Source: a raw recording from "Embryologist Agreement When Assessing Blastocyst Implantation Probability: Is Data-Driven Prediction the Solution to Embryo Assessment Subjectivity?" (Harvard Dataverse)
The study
Time-lapse videos of human IVF embryos were graded for implantation probability by embryologists and by a model, and three embryologists also gave morphology scores. The collection was made to study how such assessments compare. There are no treatment or control groups, and this embryo's grade and outcome are not given.

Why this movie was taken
It is one recording of many, not chosen for what it shows, and may be uneventful. It films one living human embryo in a round culture microwell of a time-lapse incubator (EmbryoScope-type, inferred). Grey is label-free transmitted light at one focal plane, with no fluorescent marker; the large ring is the wall of the well. There are 467 frames about 15 min apart (slightly uneven), from 0.9 h to 117.6 h on the instrument's clock; frame 100 = 25.7 h, 200 = 50.8 h, 300 = 75.9 h, 400 = 100.9 h. Clock zero is not stated (inferred: insemination). Pixel size, insemination method and culture conditions are unknown; no stimulus is recorded. The compressed source video was shrunk from 500 to 360 px, labels blanked, contrast fixed and frames not registered. Abrupt whole-field changes of position, focus or brightness are probably from the instrument or handling. A single plane hides structures out of focus.

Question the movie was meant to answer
How does this embryo's appearance change over the recording, and when?

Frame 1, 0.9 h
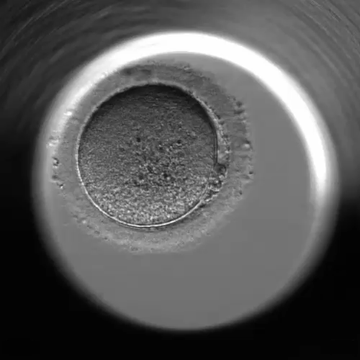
A human egg, probably inseminated within the past hour or so, sits as one large cell inside its zona pellucida, the glycoprotein shell that admits and then blocks sperm and later holds the blastomeres together. The egg carries nearly everything early development needs: maternal mRNA, proteins and mitochondria. In human embryos generally, sperm-triggered calcium oscillations complete meiosis II, two pronuclei form and break down, and cleavages divide the cytoplasm without growth. The embryonic genome takes over mainly around the 4- to 8-cell stage, before compaction and blastocyst formation. The recording, spanning almost five days, can show whether and when this embryo passes those steps.

At present the cell is undivided and no pronucleus is visible, as expected this early, although one focal plane could miss one. Its cytoplasm is granular, with coarser, darker inclusions near the centre, probably organelle clusters or lipid-rich bodies. The cell nearly fills the zona, leaving a narrow perivitelline space on one side, where small rounded bodies look like a first polar body, probably fragmented; whether a second has been extruded cannot be told. Few cumulus cells remain on the rough outer zona, so the egg has been stripped, which would fit ICSI but does not prove it.

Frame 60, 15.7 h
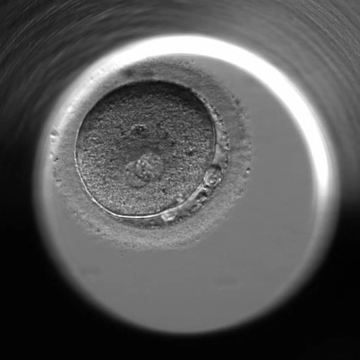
The egg has become a zygote. Two overlapping, smooth-outlined pronuclei now lie just off its centre, with granules inside that are probably nucleolar precursor bodies. This supports normal fertilization, although a third could lie out of focus. The pronuclei first show faintly at about 10.7 h, are clear by 13.2 h and then shift slightly inward. In human zygotes, the sperm aster's microtubules and dynein draw the pronuclei together while each replicates its DNA, which is probably under way here.

The cytoplasm reorganizes with them: a smoother patch opens beside the pronuclei by 13.2 h, and the coarse inclusions that had filled the centre now sit beyond it, suggesting microtubule-based sorting of organelles.

The zygote also draws back from the zona, widening the perivitelline space. At 4.9 h its cortex abruptly roughens beside the older fragments, and by 6.2 h a small bright body bulges from it there. This is probably the second polar body leaving as meiosis II ends, but the earlier fragments make its identity uncertain.

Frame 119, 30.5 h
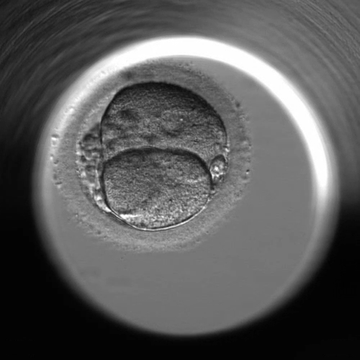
The zygote has completed its first mitosis and is now a two-cell embryo. The pronuclei first move to the cell centre, and by 20.7 h their granules crowd toward the shared interface. This supports their being nucleolar precursor bodies; in human zygotes, chromatin clusters with them there, facing the future spindle. Both pronuclei persist at 22.9 h but are gone by 25.4 h, leaving evenly granular cytoplasm, so their envelopes have probably broken down for mitosis.

Cytokinesis follows by 27.9 h. An actomyosin ring presumably drives the furrow, whose ragged, blebbing edges suggest strong cortical contraction. By 30.5 h the blastomeres have smooth outlines and press together, the cortex having relaxed. A cluster of small bodies now lies beside them where the furrow blebbed, so these are probably cytoplasmic fragments shed during division, while the polar body remains at the opposite end of the cleft. A faint round outline in one blastomere may be a re-formed interphase nucleus; one plane cannot show whether each cell has just one.

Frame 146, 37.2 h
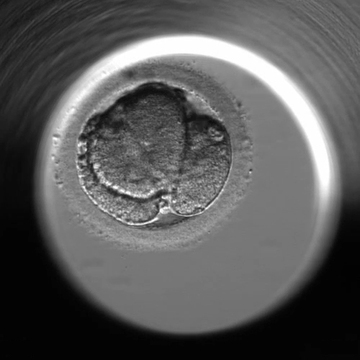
The two-cell embryo spends most of this interval in interphase, then starts its second round of cleavage. Until 36.0 h the blastomeres stay undivided, and their contact flattens from curved to almost straight by 34.0 h, probably as cortical tension relaxes and adhesion spreads. A paler central patch in one cell at 34.0 h may be its nucleus. It is unclear by 36.0 h, which could mean envelope breakdown or just focus.

By 37.2 h at least three cells are visible: a large blastomere overlaps two smaller ones, which a deep cleft separates. The smaller pair are probably sisters, with the large cell undivided or just entering division; its knobbly edge suggests an active cortex, but a fourth cell could be hidden. Such asynchrony is common in human embryos. The roughly 8–12 h since first cleavage fits a full cell cycle with DNA replication, and argues against one cell splitting directly into three.

The fragments persist beside the large blastomere, while the ring-shaped body over one smaller cell is probably the displaced polar body.

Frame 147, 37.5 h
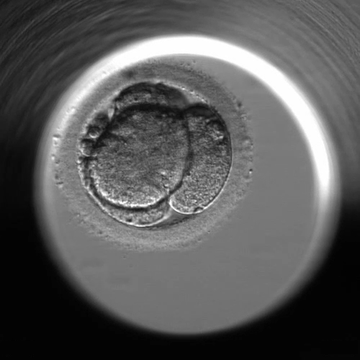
The second blastomere has now apparently divided too, bringing the embryo to about four cells. The large cell that filled the upper embryo at 37.2 h has split within about 15 minutes: a rounded cell now sits in front, and a dark boundary separates it from a second mass pressed against the zona. This supports the earlier reading that the large cell was in or near division. The new mass could instead be part of a cell lying behind the front one, so the count is not certain.

Such a fast change fits actomyosin-driven cytokinesis, with the front daughter rounding up under cortical tension. At the older cleft, the small blebs seen at 37.2 h are no longer visible, and the right-hand cell has a smoother edge, suggesting its cortex is relaxing.

The cells overlap in depth, so their division planes probably differed, as in the tetrahedral packing common in human four-cell embryos. The fragments stand out more as the dividing cell draws away from them.

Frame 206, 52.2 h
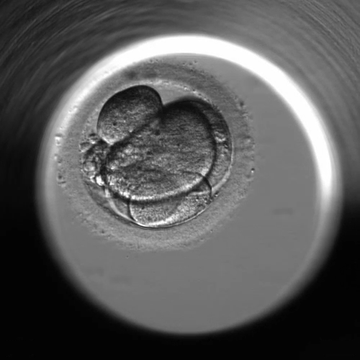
The embryo rests as four cells for about ten hours, then starts its third round of cleavage, which the front blastomere fails to complete. By 40.0 h the knobbly upper cell has smoothed, and one blastomere lies in front of three others, whose contact seams meet in a faint Y seen through it, as in tetrahedral packing. Little changes until 47.5 h, so the cells are probably in interphase, replicating DNA.

At 47.7 h the front cell lengthens and pinches at its waist, and by 48.0 h it has two rounded lobes, as expected if an actomyosin ring is constricting it. The lobes then run back together: by 49.5 h one smooth outline surrounds them, as broad as the cell before it furrowed. True daughters would each be about a fifth narrower. This is reverse cleavage, meaning failed cytokinesis or refusion, reported in roughly a quarter of biopsied human blastocysts (PMC9356443). It probably leaves two nuclei or a doubled genome in one cell, though neither can be seen.

The lower cell churns at the same time and ends visibly smaller, so it may have a hidden sister. At 51.2–52.2 h the upper cell narrows, roughens and bulges free, perhaps another attempt at division. The count is therefore at least four, with five or six possible. The fragments persist, bunched at the cells' edge.

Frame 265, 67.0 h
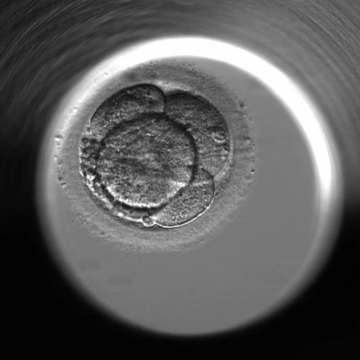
The embryo goes quiet after its disturbed cleavage, with the front blastomere still a single undivided cell. No division is visible from about 53 to 67 h, only slow repacking: by 54.7 h the bulging upper cell has settled against its neighbours and the zona, then the front cell changes from elongated to nearly circular and slides toward the fragments, uncovering the seam between the upper and right cells by 64.5 h. Such slow change fits shifting tension and adhesion in interphase better than mitosis.

The front cell stays within about 5% of its width before the failed furrow, so it still holds roughly a quarter of the egg's volume and has not divided unseen. Only four outlines can be traced in all, but the lower and upper cells look smaller than a quarter of the egg, so sisters hidden behind the front cell remain possible.

The embryo is therefore probably not arrested at four cells since 37.5 h: at least one cell entered cleavage about ten hours later and then lost its furrow. The quiet spell since then may be a long cell cycle, slowed by genome activation, chromosomal errors or poor metabolism; none can be distinguished here. In other human embryos, reverse cleavage goes with less synchronous divisions (PMC9356443). The fragments persist, now pressed along the zona.

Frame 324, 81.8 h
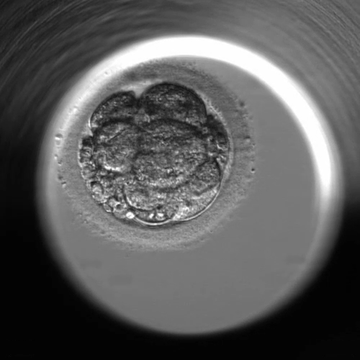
The embryo resumes cleavage, and this time the front blastomere's division holds. It is still one broad cell at 69.3 h, and by 69.5 h a deep oblique furrow separates two daughters. The clearer one is just under 0.8 of the mother's diameter, as halving the volume predicts, and it keeps its own outline. The cell cycle and cytokinesis therefore both worked here about 21–22 h after the failed furrow, though it cannot be seen whether each daughter received a normal set of chromosomes.

Other cells follow in a staggered way. The right-hand cell pulls back from the zona by 70.3 h, another cell shows along the lower zona by 70.8 h, a small rounded one appears near it by 74.0 h, and the upper blastomere is cleft in two by 77.0 h. At least seven cells are likely by 81.8 h, though overlap prevents an exact count. This spread suggests each blastomere enters mitosis on its own schedule, perhaps supported by embryonic transcription.

Small bodies multiply along the zona, probably new cytoplasmic fragments shed during these cleavages, costing the cells cytoplasm. The upper cells still bulge apart at deep notches, so the embryo has not compacted.

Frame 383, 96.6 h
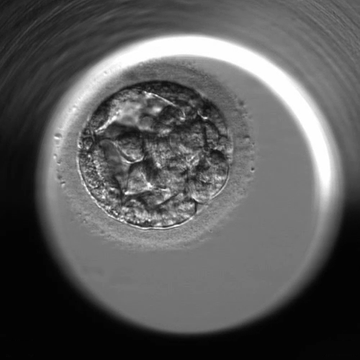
The embryo compacts, loosens, compacts again and begins to cavitate, becoming an early blastocyst. By 86.8 h the deep notches have flattened and the boundaries between cells blur, as E-cadherin adhesion and actomyosin tension at the outer surfaces would draw blastomeres together. From 87.8 to 89.1 h several rounded cells bulge out again, probably because mitosis temporarily loosens their contacts; by 91.6 h the mass is smooth once more.

Sharp seams and small gaps appear by 94.1 h, then clear spaces open quickly by 96.6 h, when the embryo nearly fills the zona. Their angular edges follow cell borders, favouring fluid between cells over vacuoles inside them. In mammalian embryos, the outer trophectoderm seals with tight junctions and pumps sodium inward, drawing water after it; separate pockets later merge into one blastocoel.

Cavitation at this age is not obviously late, despite the failed cleavage. In mouse embryos that fail cytokinesis, fluid accumulation still starts on time whatever the cell number (PMC8096435), so one lost division need not have delayed it here. Fragments stay outside the compacted mass until 94.1 h, then become hard to distinguish against the zona.

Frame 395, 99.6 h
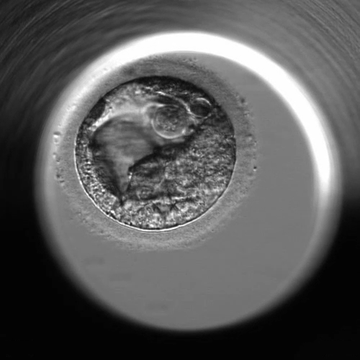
The embryo's separate fluid pockets join into one blastocoel, making it a clear early blastocyst. Most of this happens quickly: at 97.1 h inner cells still bridge the cavity, by 97.6 h only a thin link to the opposite wall remains, and by 98.1 h the space is open. This supports the earlier reading of fluid between cells, as rising pressure probably breaks weak contacts and joins the pockets.

The cells gather on one side, where bulges smooth out and seams blur, probably through renewed adhesion. This thick mass may contain the future inner cell mass, but overlying trophectoderm could make it look larger. The embryo's diameter grows only about 5%, so merging and cell rearrangement outpace swelling.

One rounded cell or large fragment stays distinct beside the cavity from 97.6 h, with a smaller body clear beside it by 99.1 h. Two hours is long for mitotic rounding, so it may be poorly integrated or excluded, though its fate is unclear.

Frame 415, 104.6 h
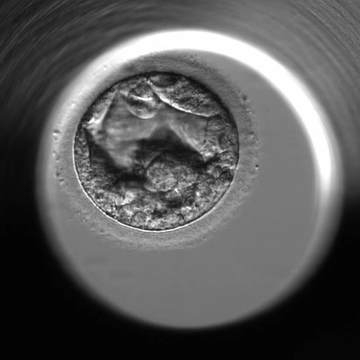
The early blastocyst remodels its wall and reopens its cavity. The blastocoel narrows by 101.3 h and cells bulge into it at 102.1 h, then it widens until 104.6 h. The embryo still fills the zona throughout, so this looks more like cells rounding and shifting than a full collapse; mitosis or a small leak through immature junctions could contribute.

One rounded wall cell or cell group then spreads: bulging at 102.1 h, it becomes a wedge by 103.8 h and a thinner sheet by 104.6 h. This fits trophectoderm flattening as sodium-driven fluid entry stretches it. Overall diameter grows only about 3%, so thinning opens more space than swelling does.

The thick mass recedes from one side and settles opposite the thinned wall. It may include the inner cell mass, but distinct lobes show it is not yet tightly compacted. The round body apparently crosses the cavity the opposite way, which argues against simple rotation. Its persistent roundness supports a poorly integrated cell or fragment.

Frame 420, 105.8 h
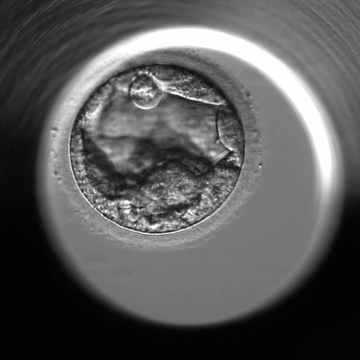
The early blastocyst is now swelling as a whole. Its diameter grows about 5% in just over an hour, roughly 15–20% in volume if it stays spherical. Earlier, thinning of the wall opened more space than swelling did; now both contribute. Trophectoderm Na⁺/K⁺-ATPase probably keeps drawing water in, and junctions must be tight enough to hold the pressure. The zona's inner face moves outward more than its outer face, so the shell is probably just starting to stretch and thin.

The upper wall cell flattens further. Beside it, a crowded patch resolves by 105.3 h into one or a few smooth-faced, lens-shaped cells meeting their neighbours at sharp corners, as expected where junctions anchor stretching trophectoderm.

In the thick mass opposite, the distinct round lobe broadens into a dome and its seams blur. This could be adhesion tightening the future inner cell mass, though a focus shift could also hide borders. The round body stays spherical beside the stretching wall, further supporting poor integration.

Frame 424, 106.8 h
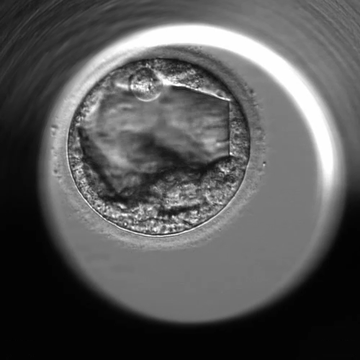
The blastocyst keeps swelling steadily and its wall comes under more tension. Its diameter rises about another 5% in an hour, roughly 15% in volume if it stays spherical, without a visible collapse. Fluid pumping by the trophectoderm therefore probably still exceeds any leak through its junctions. Particles stuck to the outer zona move apart only about 2%, supporting the earlier reading that the shell is being stretched thin.

The lens-shaped wall cell shows the load most clearly. Its cavity-facing surface bulges at 105.8 h, flattens progressively and is nearly straight between its corners by 106.8 h, while the cell thins by about a quarter. This fits passive stretching between anchored neighbours, perhaps with cortical actomyosin resisting.

The thick mass spreads lower along the wall, and its dome subsides. Seams reappear within it by 106.3–106.6 h, weakening my suggestion that adhesion was tightening it into an inner cell mass. The round body keeps its size and shape, so it apparently does not share the stretch.

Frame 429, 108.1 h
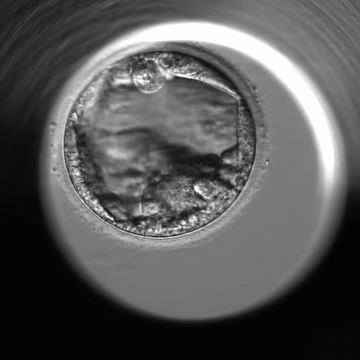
The blastocyst keeps swelling, at a similar or slightly slower rate: its diameter rises about 5% in 1.3 h, with no collapse. Trophectoderm pumping therefore still outpaces leakage. The upper wall cell thins further, tapering where it meets its neighbour, and its inner face now curves with the zona, as expected of cells stretched around a pressurised cavity.

The thick mass is being pulled open at its margins. From 107.1 h gaps and seams appear at one end, and by 107.8 h the cavity extends down to a thin wall there, crossed by a fine straight line, probably a taut cell edge or contact. The granular remainder sits farther toward the opposite end. It could contain the inner cell mass, but its visible lobes still show no tight compaction.

At that end, a smooth, clear dome bulges into the cavity at 107.6 h and shrinks to a small wedge by 108.1 h. Its clarity and speed suggest a bleb or trapped fluid pocket rather than division, though focus could contribute. The round body remains unstretched.

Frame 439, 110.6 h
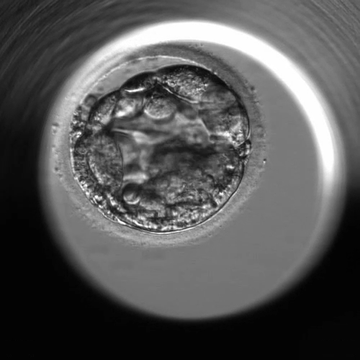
The blastocyst collapses, its first clear whole-embryo collapse in this recording. Swelling slows first, with diameter rising only about 2–3% by 110.1 h. The embryo still fills the zona at 110.3 h, but 15 minutes later it has shrunk by roughly 12–13% and pulled away from the upper zona, losing about a third of its volume if near spherical. Fluid probably escaped through a failed trophectoderm junction, perhaps at a dividing cell, with actomyosin contraction helping to expel it; no breach is visible. Parts of the wall already thicken between 109.3 and 110.1 h, and lobes bulge into the cavity at 110.3 h, which might be early contraction or a focus change.

The released wall cells become thick and domed, showing that their thinness was held by cavity pressure. The zona's inner face recoils and its outer particles draw back together about 2%, supporting elastic stretch.

Small bodies reappear between zona and embryo, probably the old excluded fragments. The thick mass's seams blur by 109.8 h, but the collapse prevents judging inner cell mass compaction. Human blastocysts usually re-expand after collapse (PMC10546075).

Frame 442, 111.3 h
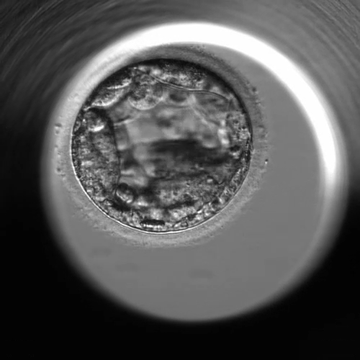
The blastocyst recovers quickly from its collapse and fills the zona again. The upper gap narrows by 110.8 h and is gone by 111.1 h, as the embryo's mean diameter rises about 3% (roughly 9% in volume if near spherical). The trophectoderm has probably resealed, letting Na⁺/K⁺-ATPase-driven fluid entry outpace leakage; relaxing cortical actomyosin could also help its cells spread. So the leak was probably brief, without lasting wall damage.

The upper wall cells lose their domed outlines and press along the zona, while the largest cell's inner face stretches into a long, smooth arc. The cell along one side stays thick, so tension is not yet uniform. The zona's outer particles stay about as close as before, so the embryo has refilled the relaxed shell without visibly stretching it again.

One rounded, granular cell still hangs beneath the upper wall, moving outward with it, which suggests it is attached. The thick mass remains blurred, so a compact inner cell mass cannot be identified.

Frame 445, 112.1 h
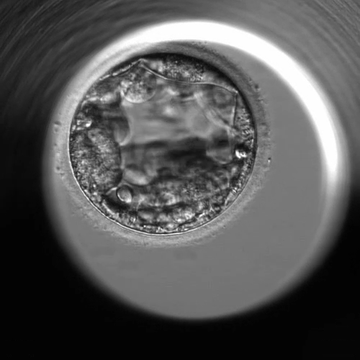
The blastocyst continues to re-expand and is now loading its zona again. Its diameter rises about 4% in 45 minutes, roughly 12–13% in volume if near spherical, with no pause or second collapse. The trophectoderm barrier must therefore be holding pressure, supporting a brief leak that resealed. Particles on the outer zona separate by only about 1%, so the shell's stretch is just resuming.

Tension now returns to more of the wall. The cell beside the large upper one develops a straight inner face by 111.6 h, meeting it at a sharp corner. A second corner is clear by 112.1 h, where the wall next to it has thinned to a strip. Such corners probably mark junctions anchoring cells under load. The thick side cell, or cell group, barely thins, so it may be stiffer or better attached.

The rounded granular cell still hangs inside the wall without flattening, suggesting it does not carry this load. Deeper material remains too blurred to identify an inner cell mass.

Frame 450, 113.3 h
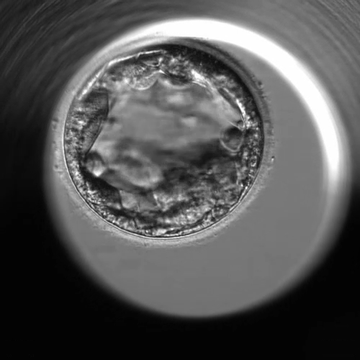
The blastocyst speeds up its re-expansion and now draws its thick side wall into the stretch. Its diameter rises about 7% in 1.25 h, roughly 20–25% in volume if near spherical, with no collapse, so the barrier is still holding against the trophectoderm's fluid pumping. Outer zona particles separate by about 2–3%, so the shell is stretching again.

The thick side cell, or cell group, is intact at 112.3 h but gives way by 112.6 h. A rounded lobe remains above the opened gap until 112.8 h, then by 113.1 h becomes a straight-faced wedge tapering to a sharp corner. My suggestion that this region resists thinning was therefore premature, although a cell leaving focus could exaggerate the change. The corner on the opposite side smooths into a continuous curve, probably as tension evens out.

The upper cell's smooth inner face breaks into several overlapping outlines, more likely neighbours entering view than division. The hanging granular cell becomes shallower and may be joining the wall. No compact inner cell mass can be identified.

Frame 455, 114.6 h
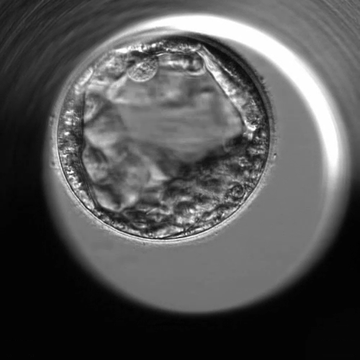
The blastocyst keeps expanding without a collapse. Its mean diameter rises about 5% in 1.25 h, roughly 15% in volume if near spherical, while outer zona particles separate by another 2–3%. Fluid pumping therefore still outpaces leakage and stretches the shell further.

Wall cells on both sides now carry the load. The former wedge on one side flattens into a thin granular strip, and by 113.8 h the opposite wall has pulled into a straight face that ends at sharp corners, probably junctional anchors.

Under the upper wall, smooth, clear lobes change number and shape between successive frames, then flatten by 114.6 h. A bright lobe on the opposite wall appears only at 113.6 h. Such turnover suggests blebbing, where fluid pressure pushes membrane off a weakened actin cortex, though focus may contribute. The granular cell beside these lobes rounds up and bulges further inward, so my suggestion that it was joining the wall was probably wrong. The separate round body fades from view after 113.8 h, perhaps only out of focus. The lobed lower mass still shows no compact inner cell mass.

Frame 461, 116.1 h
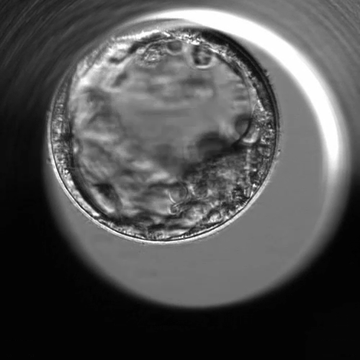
The blastocyst keeps expanding and pulls its wall into a thinner, rounder shell. Its mean diameter rises about 6–7% in 1.5 h, roughly 20% in volume if near spherical, and outer zona particles separate by about 3%, so fluid pumping still outpaces leakage and stretches the shell further.

The wall face that was straight at 115.1 h bows outward from 115.3 h, thins, and loses its sharp lower corner by 115.8 h. Rising pressure is probably spreading tension across neighbouring cells instead of concentrating it at junctional anchors.

The hanging granular cell stays round until 115.3 h, then loses its smooth outline by 115.6 h and leaves a flatter granular patch. It may have spread into the wall after all, or ruptured; focus alone explains less, since its granules stay sharp.

Under the upper wall, one clear lobe persists from 115.1 h, and new ones bulge beside the former corner by 115.8–116.1 h. This persistence weakens my blebbing reading for the upper lobe, which could be a fluid-filled vesicle. No compact inner cell mass is identifiable.

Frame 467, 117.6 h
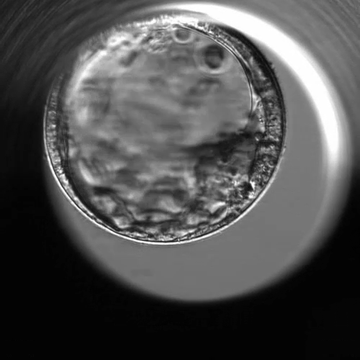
The blastocyst is still expanding when the recording ends. Its mean diameter rises about 6% in 1.5 h, roughly 20% in volume if near spherical, with no second collapse. Trophectoderm pumping therefore still outpaces leakage, stretching the zona further, but the embryo has not hatched.

Near the former corner, the clear domes shrink from 116.6 h and are gone by 117.1 h. Their loss fits blebs being retracted by a rebuilt actin cortex, or vesicles emptying, though focus could contribute. The upper lobe instead looks increasingly round and separate from the wall by 117.6 h. This further favours a vesicle or poorly integrated cell over a bleb.

The adjacent wall's inner face bends at one point at 117.1 h, then smooths into an arc ending at a Y-shaped corner, probably a loaded junction. The wall there is not visibly thinner, so stretching is uneven, or cells overlap in depth.

The granular mass remains below, but no compact inner cell mass can be identified. This is an expanded blastocyst whose implantation potential cannot be judged here.

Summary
A fertilized human egg divides its cytoplasm, seals cells into an epithelium, then pumps itself into a fluid-filled blastocyst. A second polar body probably leaves near 4.9 h. Two pronuclei are clear by 13.2 h and gone by 24.9 h, and the first cleavage is done by 27.4 h. The embryo sheds fragments beside the furrow. About four cells are present by 37.5 h. At 47.7–48.0 h the front blastomere furrows into two lobes, but they run back together by 49.5 h, leaving one cell of the original size. No division is visible from about 53 h until 69.5 h, when that cell divides successfully. Staggered divisions give at least seven cells by 81.8 h. Blastomeres compact by 86.8 h, loosen from 87.8 h and compact again by 91.6 h, probably through E-cadherin adhesion and actomyosin tension. Fluid spaces open by 96.6 h and merge by 98.1 h. Trophectoderm ion pumping then probably drives the swelling, which stretches the wall and zona. The blastocyst collapses between 110.3 and 110.6 h and refills the relaxed zona by 111.1 h. It is still expanding, unhatched, at 117.6 h. Its diameter is then about 1.4–1.5 times that at 104.6 h, or roughly three times the volume if near spherical.

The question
The movie answers this clearly for the main sequence and partly for the details. The embryo goes from an undivided egg (0.9 h) to a zygote with two visible pronuclei (13.2–24.7 h), two cells (27.4 h), about four cells (37.5 h), a third round of cleavage in which at least one cell fails (47.7–49.5 h), a quiet spell, successful cleavage (69.5–81.8 h), compaction (86.8–91.6 h), cavitation (96.6–98.1 h) and an expanded blastocyst (117.6 h), with one clear collapse near 110.5 h. Exact cell counts after four cells, the identity of the second polar body and inner cell mass formation stay uncertain, because one plane hides overlapping cells. The movie cannot show nuclei after cleavage, chromosome content or implantation potential, or how graders would score this embryo.

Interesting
1. One blastomere furrows and then reverses, about ten hours after the four-cell stage begins, yet the embryo cavitates by 96.6 h. I am confident of the reversal, because the cell keeps its width for the next 17 h and its later daughters are just under 0.8 as wide. I am unsure whether cytokinesis failed or finished daughters refused, and whether other cells divided out of view. Reverse cleavage is common in human embryos and was not linked to blastocyst ploidy in one series, though blastocyst quality was lower (PMC9356443). In mouse mutants that fail cytokinesis, fluid accumulation starts on time whatever the cell number (PMC8096435). Live DNA and membrane labels in donated embryos would show whether the cell became binucleate and how its nuclei later segregated.

2. The blastocyst loses about a third of its volume within 15 minutes and touches the zona again within half an hour, while the zona recoils slightly. It needs about two hours to regain its former size. Many studies count only losses of at least half the volume as collapse (PMC10546075), so this one is modest. It suggests a brief junctional leak that resealed, inside an elastic shell. I am confident of the collapse, less so of the mechanism. Live junction and actin labels, a fluorescent leak tracer and ouabain to block pumping could separate leakage, contraction and refilling.

3. Rounded bodies stay beside the stretching wall, and no compact inner cell mass is identifiable. They could be excluded cells, vesicles or fragments; I cannot tell which. Confocal staining for DNA, CDX2, NANOG and cell death, with sequencing of isolated bodies, would identify them and locate any inner cell mass.

